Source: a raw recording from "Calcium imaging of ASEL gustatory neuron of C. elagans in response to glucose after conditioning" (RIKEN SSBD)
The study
The authors image calcium in the gustatory neuron ASEL of adult C. elegans while glucose at the nose is changed, after different overnight feeding. Groups are naive wild type (control), glucose-conditioned wild type, and conditioned unc-13(e51), a mutant defective in synaptic transmission.

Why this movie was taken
It is one of several recordings of conditioned wild-type worms, collected to compare the groups. This worm was fed overnight on a NaCl-free plate with 100 mM glucose, then its head was held in a microfluidic device. ASEL expresses the FRET calcium indicator YC2.60. Three panels show the same field: CFP (left), YFP (middle; shared grey scale, gamma 0.65) and YFP/CFP ratio (right), from blue (1.2 or less, lower calcium) through cyan, green and yellow to red (2.9 or more, higher calcium); brightness follows total fluorescence. Glucose starts at 15 mM, drops to 0 mM at about frame 101 (55 s) and returns to 15 mM at about frame 201 (110 s); switch frames are inferred from the protocol. 241 frames, about 0.55 s apart, 132 s; 0.4 µm per pixel. Background-subtracted and smoothed; no motion, bleaching or bleed-through correction. Colour at dim edges or in autofluorescent tissue is not a calcium readout.

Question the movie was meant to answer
Does the ratio in ASEL change when glucose is stepped down or up after glucose conditioning, and if so when and in which direction?

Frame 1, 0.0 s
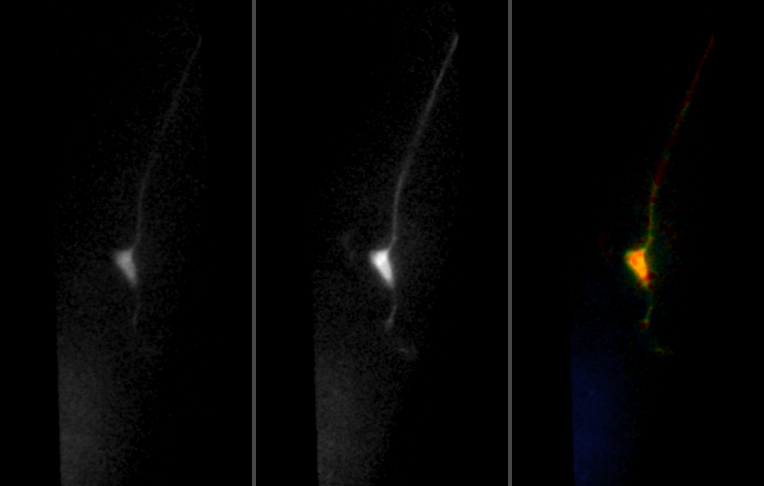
ASEL, the left ASE gustatory neuron, is sampling 15 mM glucose at the worm's nose. Its long dendrite runs forward from the wedge-shaped cell body toward the nose tip, where the sensory cilium meets the outside fluid; the dendrite leaves the imaged field first, so the cilium itself is not seen. A thinner process leaves the opposite side of the cell body and is probably the axon, which in ASE neurons carries output to the nerve ring.

In other work, ASEL is an ON cell for salt: rising NaCl drives the receptor guanylyl cyclase GCY-14, cGMP opens TAX-2/TAX-4 channels in the cilium, and the depolarization opens EGL-19 calcium channels along the dendrite and cell body (PMC6401061). How it handles glucose after overnight glucose feeding without salt is the question here, tested by a step to 0 mM and back. When calcium binds YC2.60, energy transfer from CFP to YFP increases and the ratio climbs.

Before any step, the cell body already reads in the upper part of the ratio scale, with much more room to fall than to rise. One frame cannot tell whether this is steady rest or ongoing activity, and the uncorrected ratio does not give absolute calcium. The patchy values along the faint dendrite and axon are probably noise, and the low-ratio tissue behind is autofluorescence, so the cell body is the reliable readout.

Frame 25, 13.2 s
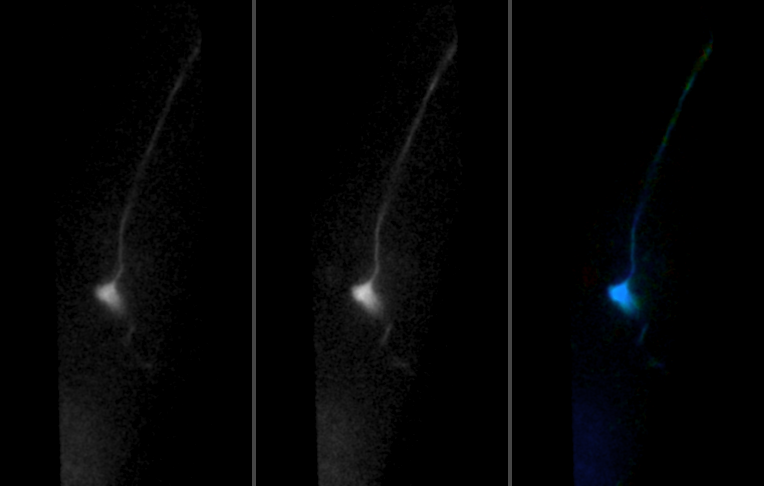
ASEL's calcium is probably falling from an already raised level, although glucose at the nose should still be 15 mM. The cell-body ratio drops from near the top of its scale (about 2.7) to the lower part (about 1.4) as one smooth decay that slows as it goes, with a time constant near 5 s. CFP brightens as YFP dims, as expected when YC2.60 releases calcium and loses energy transfer; movement or defocus alone would not readily do this. The starting ratio was therefore not a steady baseline.

Pumps and exchangers may be clearing calcium after a transient triggered by excitation-light onset, handling, or earlier glucose exposure. Early YFP bleaching or photoswitching could also shift the channels oppositely, so part of the drop may be optical, although other worms recorded the same way do not start with so large a fall. The dendrite and axon follow downward, making their earlier high values look less like pure noise.

The cell body also shifts backward and forward, so the held head is still moving; the nose tip lies outside the imaged field, so it cannot serve as a fixed point. None of this is a response to the glucose step-down.

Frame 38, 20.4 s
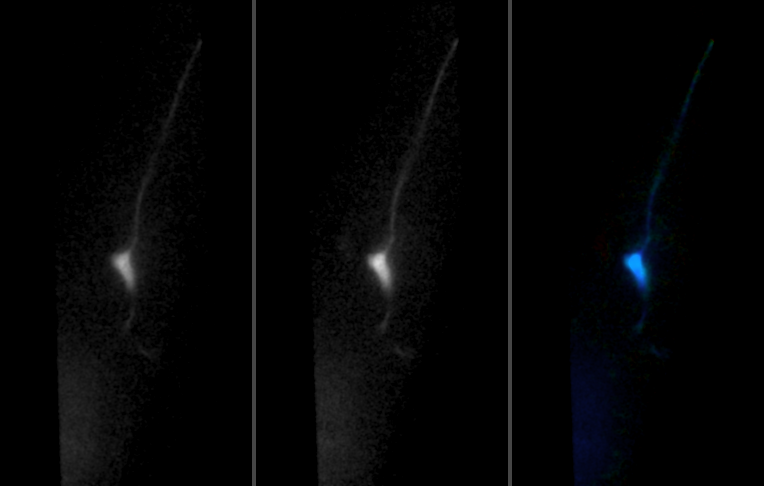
ASEL is settling toward a low, nearly steady calcium level while glucose should still be 15 mM. The cell-body ratio stays in the lower part of its scale and drifts down only slightly, close to the frame-to-frame flicker, with no new transient. This flattening fits pumps and exchangers bringing calcium back toward rest. It argues against steady bleaching as the main cause of the earlier steep drop, but fast photoswitching would also level off. The neuron now has more visible room to rise than to fall.

The head keeps moving: the cell body slides backward and forward repeatedly, ending closer to the nose, probably through body-wall muscle contraction against the channel. The dendrite appears shorter when the cell body is forward, mainly because more of it has left the imaged field, so its length says nothing about compression or stretch. The ratio does not follow these strokes, so movement is not visibly driving ASEL; differing values along the cell's edge are probably motion and blur.

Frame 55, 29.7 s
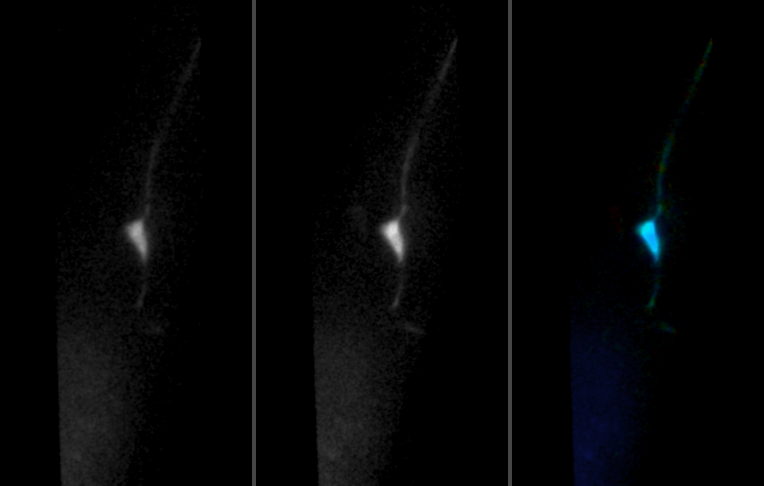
ASEL's calcium is probably starting to rise on its own, about 25 s before the inferred glucose step-down. The cell-body ratio stays low, within its usual flicker, until about 28.6 s, then climbs from about 1.46 to 1.58 by 29.7 s across the whole cell body. CFP dims by almost a tenth while YFP holds steady, so energy transfer in YC2.60 has increased, as expected if it is binding calcium. The dendrite shifts upward too, and the axon perhaps slightly, though both are dim. Bleaching would not readily produce this reversal.

Calcium may be entering through voltage-gated channels after a spontaneous depolarization, or after input from other neurons. A small, unplanned change in fluid at the nose could do the same.

The rise coincides with a quick slide of the cell body toward the nose. Earlier strokes left the ratio flat, so a pure motion artefact seems unlikely, but mechanical or movement-related input remains possible. With the rise still under way in the last frame, its size and duration are unknown, and the pre-step baseline is less settled than I described.

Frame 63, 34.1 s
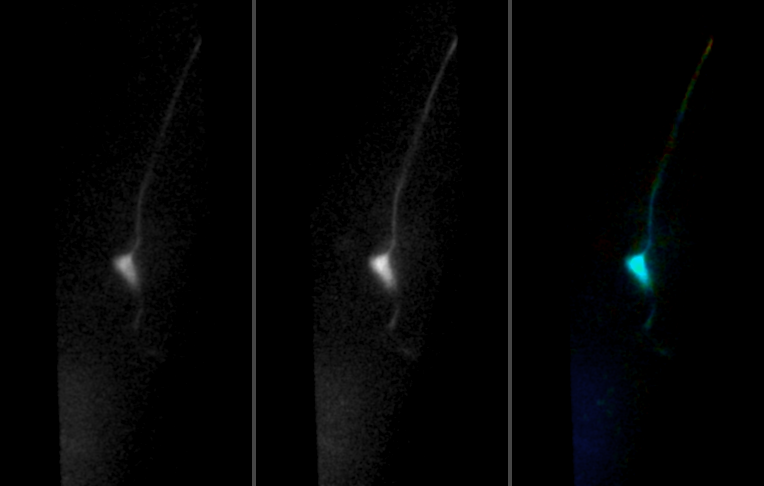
ASEL lifts its calcium and then largely keeps it there, with no programmed glucose change, so the rise was real rather than one noisy frame. The cell-body ratio climbs to about a third of its scale (near 1.75) by about 31.4 s, mainly as YFP brightens, then eases over the next 2 s. By 34.1 s it has flattened near 1.67, still above its 29.7 s level and about two thirds of the way up from the level before the rise.

This looks more like a small step with a brief overshoot than a finished transient. Calcium entry probably slows after about 2 s but does not stop, so entry and clearance balance at a higher level; slow calcium release from YC2.60 could also stretch the decay. The cilium is outside the field, so where the signal began cannot be told.

The peak occurs with the cell body close to the nose, and the early easing overlaps its slide backward. Yet the cell body ends farther back than where the rise started, and the ratio remains raised, so position alone does not explain the change. Movement-linked input remains possible. Such spontaneous events set the size a step response must exceed.

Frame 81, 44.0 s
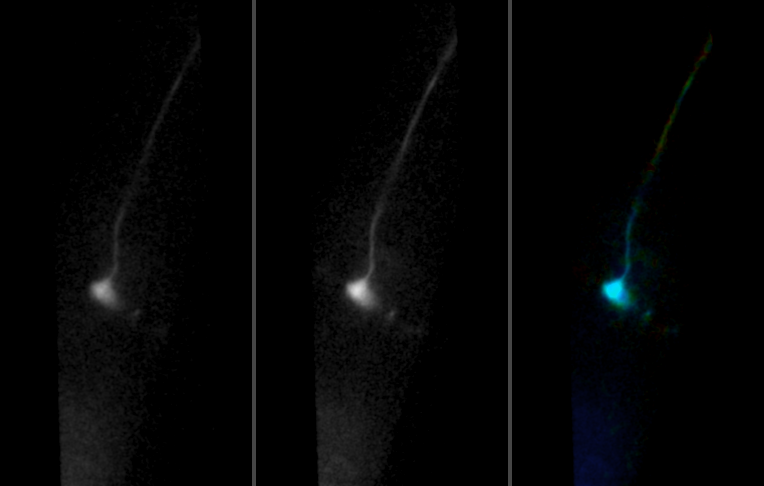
ASEL eases only slowly from its raised calcium level, with glucose still scheduled at 15 mM and no clear new transient. The cell-body ratio drifts from about 1.67 at 34.1 s to about 1.56 by 43 s, then turns up slightly in the last frame. A small uptick near 37 s is close to the frame-to-frame flicker. Even at its lowest the ratio stays above the level of about 1.44 that preceded the rise, so recovery is still incomplete after some 10 s. Continued low calcium entry would explain this better than slow release from YC2.60 alone.

The head is still moving. The cell body slides backward until about 36 s, toward the nose until about 41 s, then backward again by 44.0 s, where it looks rounder and its axon appears foreshortened, probably because the head has tilted. The ratio changes little across the noseward slide, which weakens the idea that such movement alone produced the earlier rise.

ASEL thus nears the step-down, 11 s away, from a fairly low but shifting level: a rise would be easier to see than a drop.

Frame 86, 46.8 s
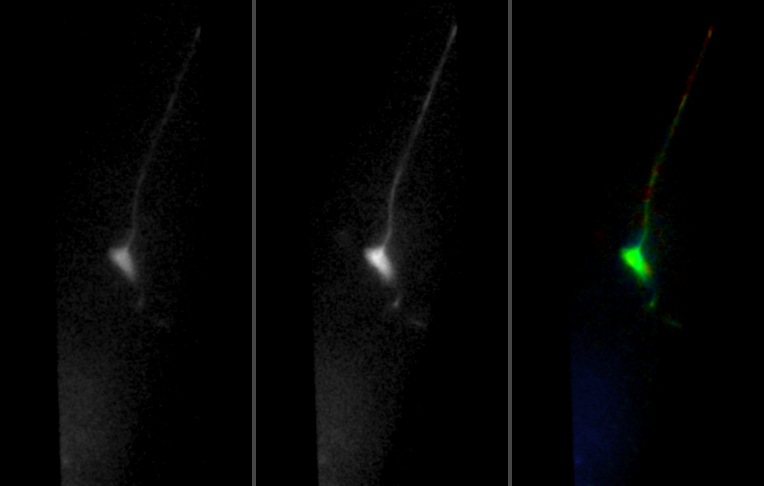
ASEL fires a second calcium transient about 10 s before the inferred step-down, so its activity at nominally constant 15 mM glucose recurs. The cell-body ratio climbs from the lower part of its scale to about the middle between 44.0 and 45.6 s, then levels off and is still high at 46.8 s. CFP dims while YFP stays bright, as expected when YC2.60 binds calcium. The dendrite near the cell body rises too, but is too dim to show whether the signal began at the cilium.

Most of the rise comes while the cell body is nearly still; its slide toward the nose follows, mainly after 45.6 s. That order argues against the slide causing this rise, although the preceding backward stroke or a tilt could contribute.

Calcium entry probably slows as the ratio levels, balancing clearance. Spontaneous depolarization, input from other neurons or unplanned fluid changes remain possible. ASEL may no longer meet the step from the low level I expected.

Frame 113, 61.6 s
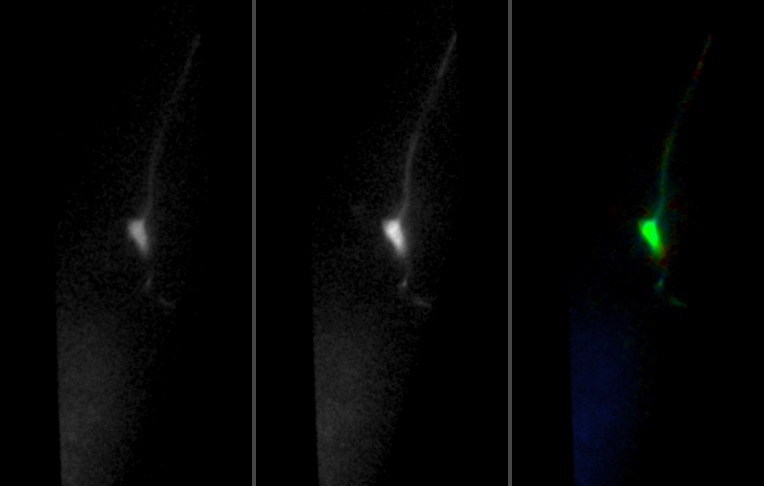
ASEL answers the inferred glucose step-down (about 55 s) with its largest calcium rise since the initial decline. The second transient had only about half cleared by 51.7 to 52.8 s, so the neuron met the step from a level still above its earlier low. The cell-body ratio creeps up from 53.4 s (about 1.8 to 2.0), then jumps to about 2.6 in a single frame interval, 55.0 to 55.6 s, exactly when the switch is expected. CFP dims as YFP brightens, and the dendrite and axon rise too. The ratio then decays to mid-scale by 61.6 s, still above its pre-step level although glucose should remain absent.

If causal, this is a response to glucose removal, opposite in direction to ASEL's salt ON response. So abrupt a jump fits regenerative depolarization, which in other work NaCl triggers in ASEL through EGL-19 calcium channels (PMC6401061); inactivation or adaptation then probably lets clearance dominate.

The cell body slips a little noseward during the jump, but at 61.6 s it lies at least as near the nose and the ratio is lower, so position does not explain the peak. The earlier creep may be spontaneous or an early trace of the switch. The timing and size favour a step response, but flow or osmotic change at the switch remains possible.

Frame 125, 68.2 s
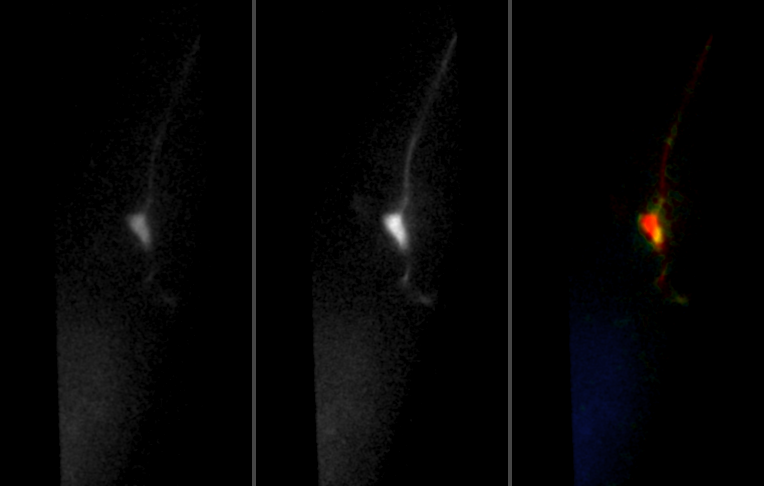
ASEL enters a second calcium rise while glucose should still be absent, about 9 to 12 s after the inferred step-down. The cell-body ratio hovers near mid-scale until 64.4 s, apart from a small bump near 62 s, then climbs in about 2 s to near the top of its scale (2.0 to 2.7) and levels off, slightly above the first peak. CFP dims while YFP brightens, and the dendrite and axon shift upward too, as expected if YC2.60 is binding calcium throughout the neuron.

My previous picture of brief entry followed by adaptation now looks incomplete: calcium entry has resumed and outpaces clearance. Glucose removal may keep ASEL depolarized or more excitable, with voltage-gated channels or calcium stores amplifying the signal. Delayed input from other neurons could also contribute; the conditioned unc-13 worms help test that.

The cell body slides slightly noseward before 64.9 s, while most of the rise follows with little movement, so motion is a poor explanation. This peak exceeds both pre-step transients, favouring a step-down effect, though its delay leaves spontaneous activity possible.

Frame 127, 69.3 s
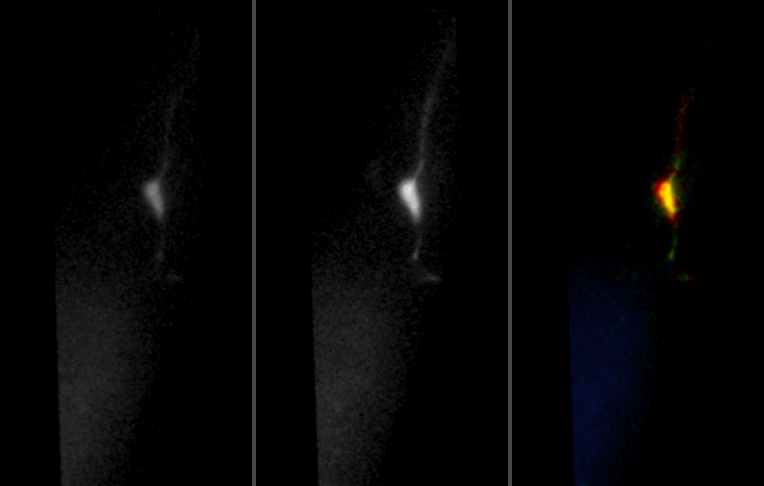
ASEL still holds its calcium high about 14 s after the inferred step-down, and nothing here shows a real fall. Over 1.1 s the cell-body ratio slips slightly, from about 2.8 to 2.6, but YFP dims without CFP brightening in return as it should when YC2.60 releases calcium; both channels dim. The dip is therefore probably optical.

The head makes a quick stroke at the same time: the cell body slides noseward, fastest after 68.8 s, and the dendrite blurs and fades forward, probably as the head tilts out of focus. Blur or channel misalignment could leave the high-ratio rim along one side of the cell body, so that rim is unlikely to mark a local calcium domain.

Calcium entry and clearance are probably close to balance after the second rise, with ASEL far above its pre-step level without glucose.

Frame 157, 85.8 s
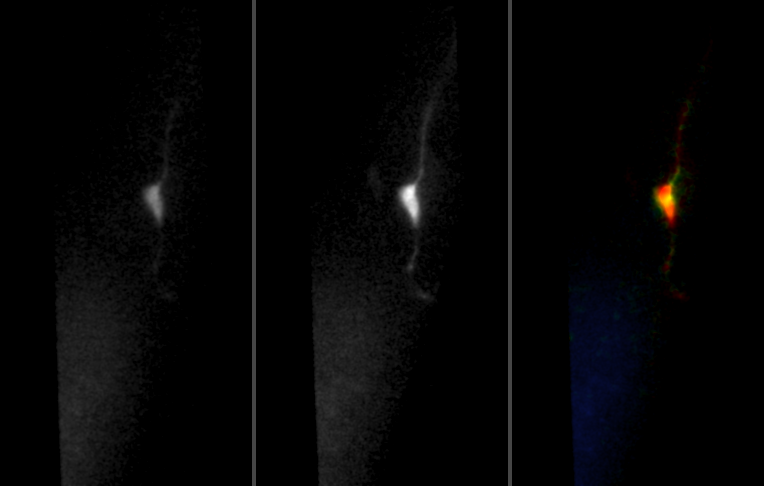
ASEL holds its calcium high throughout this interval, about 14 to 31 s after the inferred step-down. The cell-body ratio is near the top of its scale at 72.0 s, dips at 74.8 s, climbs again toward 83.0 s and is slightly lower at 85.8 s, never returning to its pre-step level. These swings are small enough to be partly flicker, and the dendrite and axon stay raised as well.

The pre-step rises and the first peak after the step each sagged within a few seconds, so a persistent state now looks likelier than another brief event. Continued depolarization probably keeps calcium entry roughly balanced with clearance, through slowly inactivating channels or closely spaced transients. YC2.60's high affinity and slow release could smooth these together, and near-saturation could hide further rises.

Apart from finishing its stroke at the start, the cell body shifts only modestly, so motion poorly explains the plateau. It fits a sustained response to glucose removal, but ASEL also began the movie high at 15 mM; glucose return will help test the link.

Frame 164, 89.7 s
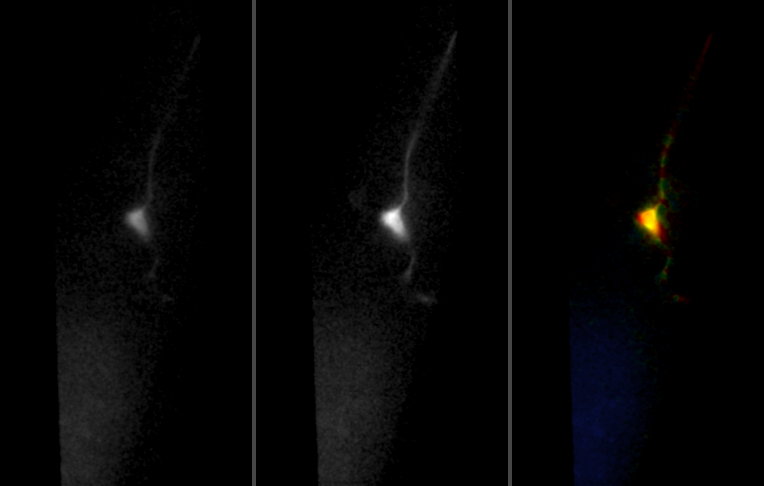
ASEL's calcium has probably eased a little from its plateau, but it stays well above the pre-step level some 35 s after the inferred glucose removal. The cell-body ratio steps from about 2.7 to 2.6 between 85.8 and 86.3 s, then flickers near 2.55 through 89.7 s without falling further. CFP brightens slightly as YFP dims, and the dendrite and axon shift down at the same time, so a modest real drop is likely.

The step precedes the main movement: the cell body slides backward mostly after 88.0 s, as more of the dendrite comes back into focus, probably because the head tilts. That stroke therefore does not explain the drop.

Calcium entry has probably weakened through partial channel inactivation or sensory adaptation, settling at a slightly lower balance with clearance. Because the decline begins well before glucose is due back, a later fall need not be caused by its return.

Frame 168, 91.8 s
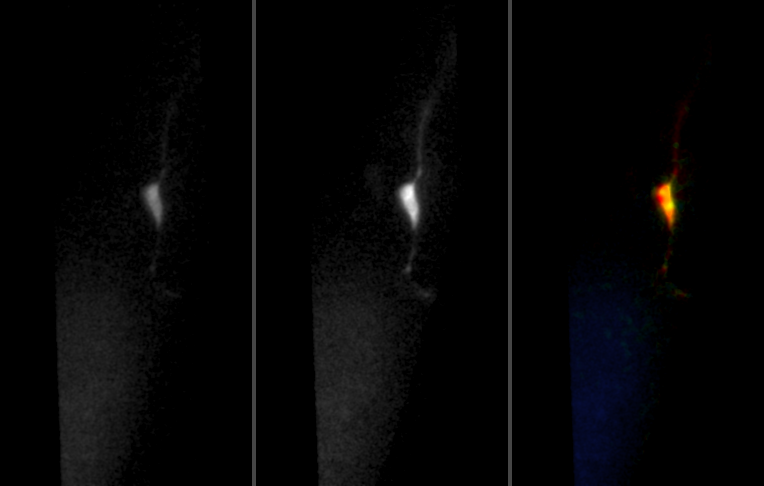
ASEL's calcium probably edges back up about 35 to 37 s after the inferred glucose removal, partly reversing the easing I described at 89.7 s. The cell-body ratio moves from the upper-middle part of its scale toward the top, mostly by 90.8 s, and stays there through 91.8 s. CFP dims while YFP remains bright, and the dendrite near the cell body also shifts upward, as expected if YC2.60 is binding more calcium.

The change is small and overlaps a noseward slide that is fastest before 90.2 s. The cell body looks narrower and the dendrite fades toward the nose, probably because the head rotates or tilts, so part of the rise could be optical. The uneven high-ratio patch at 91.3 s is probably misalignment.

If real, renewed entry through voltage-gated channels is slightly outpacing clearance. That fits a fluctuating plateau better than steady adaptation, with glucose still due to be absent.

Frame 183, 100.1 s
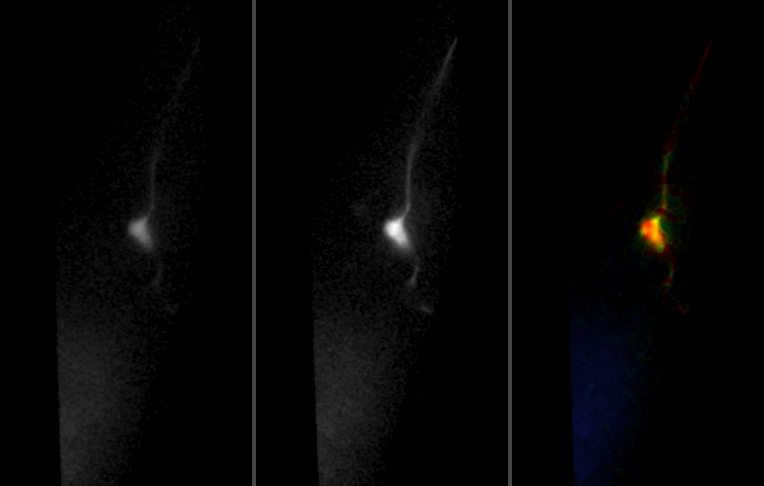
ASEL keeps its calcium high through about 45 s after the inferred glucose removal, with no lasting rise or recovery. The cell-body ratio eases slightly into the upper-middle part of its scale by about 97.4 s and is a little higher again at 99.0 to 100.1 s, swings close to flicker. The small rise I described at 91.8 s therefore did not build, and is better read as fluctuation around a plateau.

Such persistence probably needs continuing calcium entry, through slowly inactivating channels or repeated small depolarizations, since ASEL's earlier, smaller rises sagged from their peaks within seconds.

The head makes another backward stroke, mostly after 97.4 s: the cell body retreats and more of the dendrite comes into focus. The plateau survives this, so it does not depend on head position. Uneven ratios across the cell body and the lower values in the nearby dendrite at 100.1 s are probably misalignment from that motion.

ASEL thus approaches glucose return, 10 s away, with ample room to fall but little visible room to rise.

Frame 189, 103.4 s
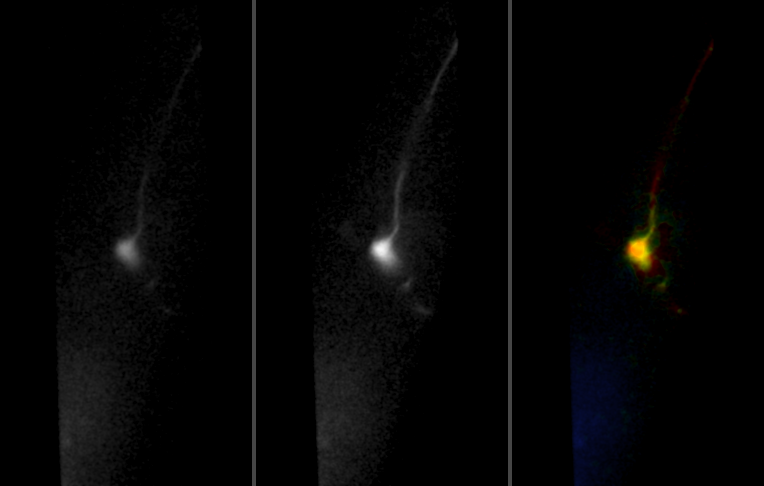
ASEL keeps its calcium high to about 48 s after the inferred glucose removal, with no clear new event. The cell-body ratio dips slightly by 101.2 s, recovers by about 102.3 to 102.8 s and is slightly lower again at 103.4 s, always in the upper part of its scale and well above the pre-step level. Calcium entry and clearance are probably still nearly balanced, so the plateau is not resolving before glucose returns.

These small swings follow head movement: the ratio eases as the cell body slides backward, rises as it moves noseward, and eases again with a faster backward stroke after 102.8 s. They are therefore probably mostly optical, although movement-linked input could contribute. I overstated the plateau's independence from position: its high level survives these strokes, but its fine fluctuations may not.

During the last stroke, the far part of the presumed axon barely moves as the cell body approaches it, so the tissue there probably shifts less and the process slackens or tilts.

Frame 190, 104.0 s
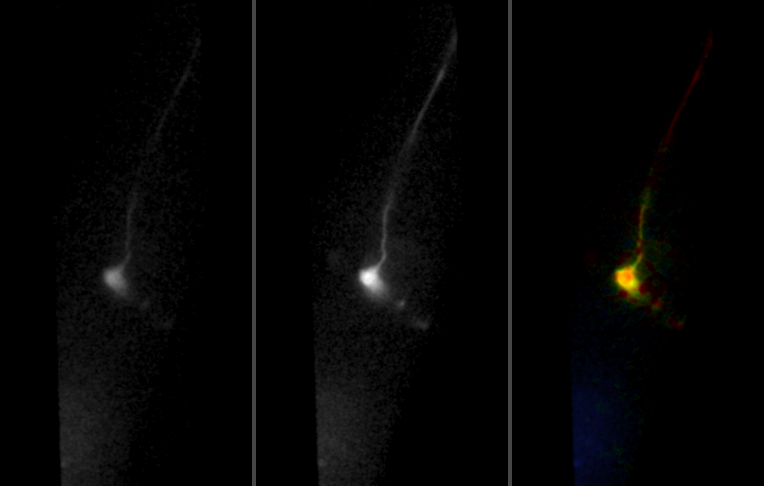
ASEL still holds its calcium high about 49 s after the inferred glucose removal, through the fastest part of a backward head stroke. The cell-body ratio stays in the upper part of its scale, with a centre perhaps slightly higher than at 103.4 s, a difference within flicker. Calcium entry and clearance therefore probably remain nearly balanced. The very high values beside the cell body and around the axon lie in dim, moving regions, so they are probably misalignment rather than local calcium signals.

The cell body moves sharply backward in half a second, probably as body-wall muscles pull the head back. This draws more of the dendrite into the imaged field and into focus, so its greater visible length is not evidence of stretch. The far part of the axon now moves backward too, though less than the cell body, so the surrounding tissue is not as stationary as I suggested at 103.4 s and the process between them slackens or tilts.

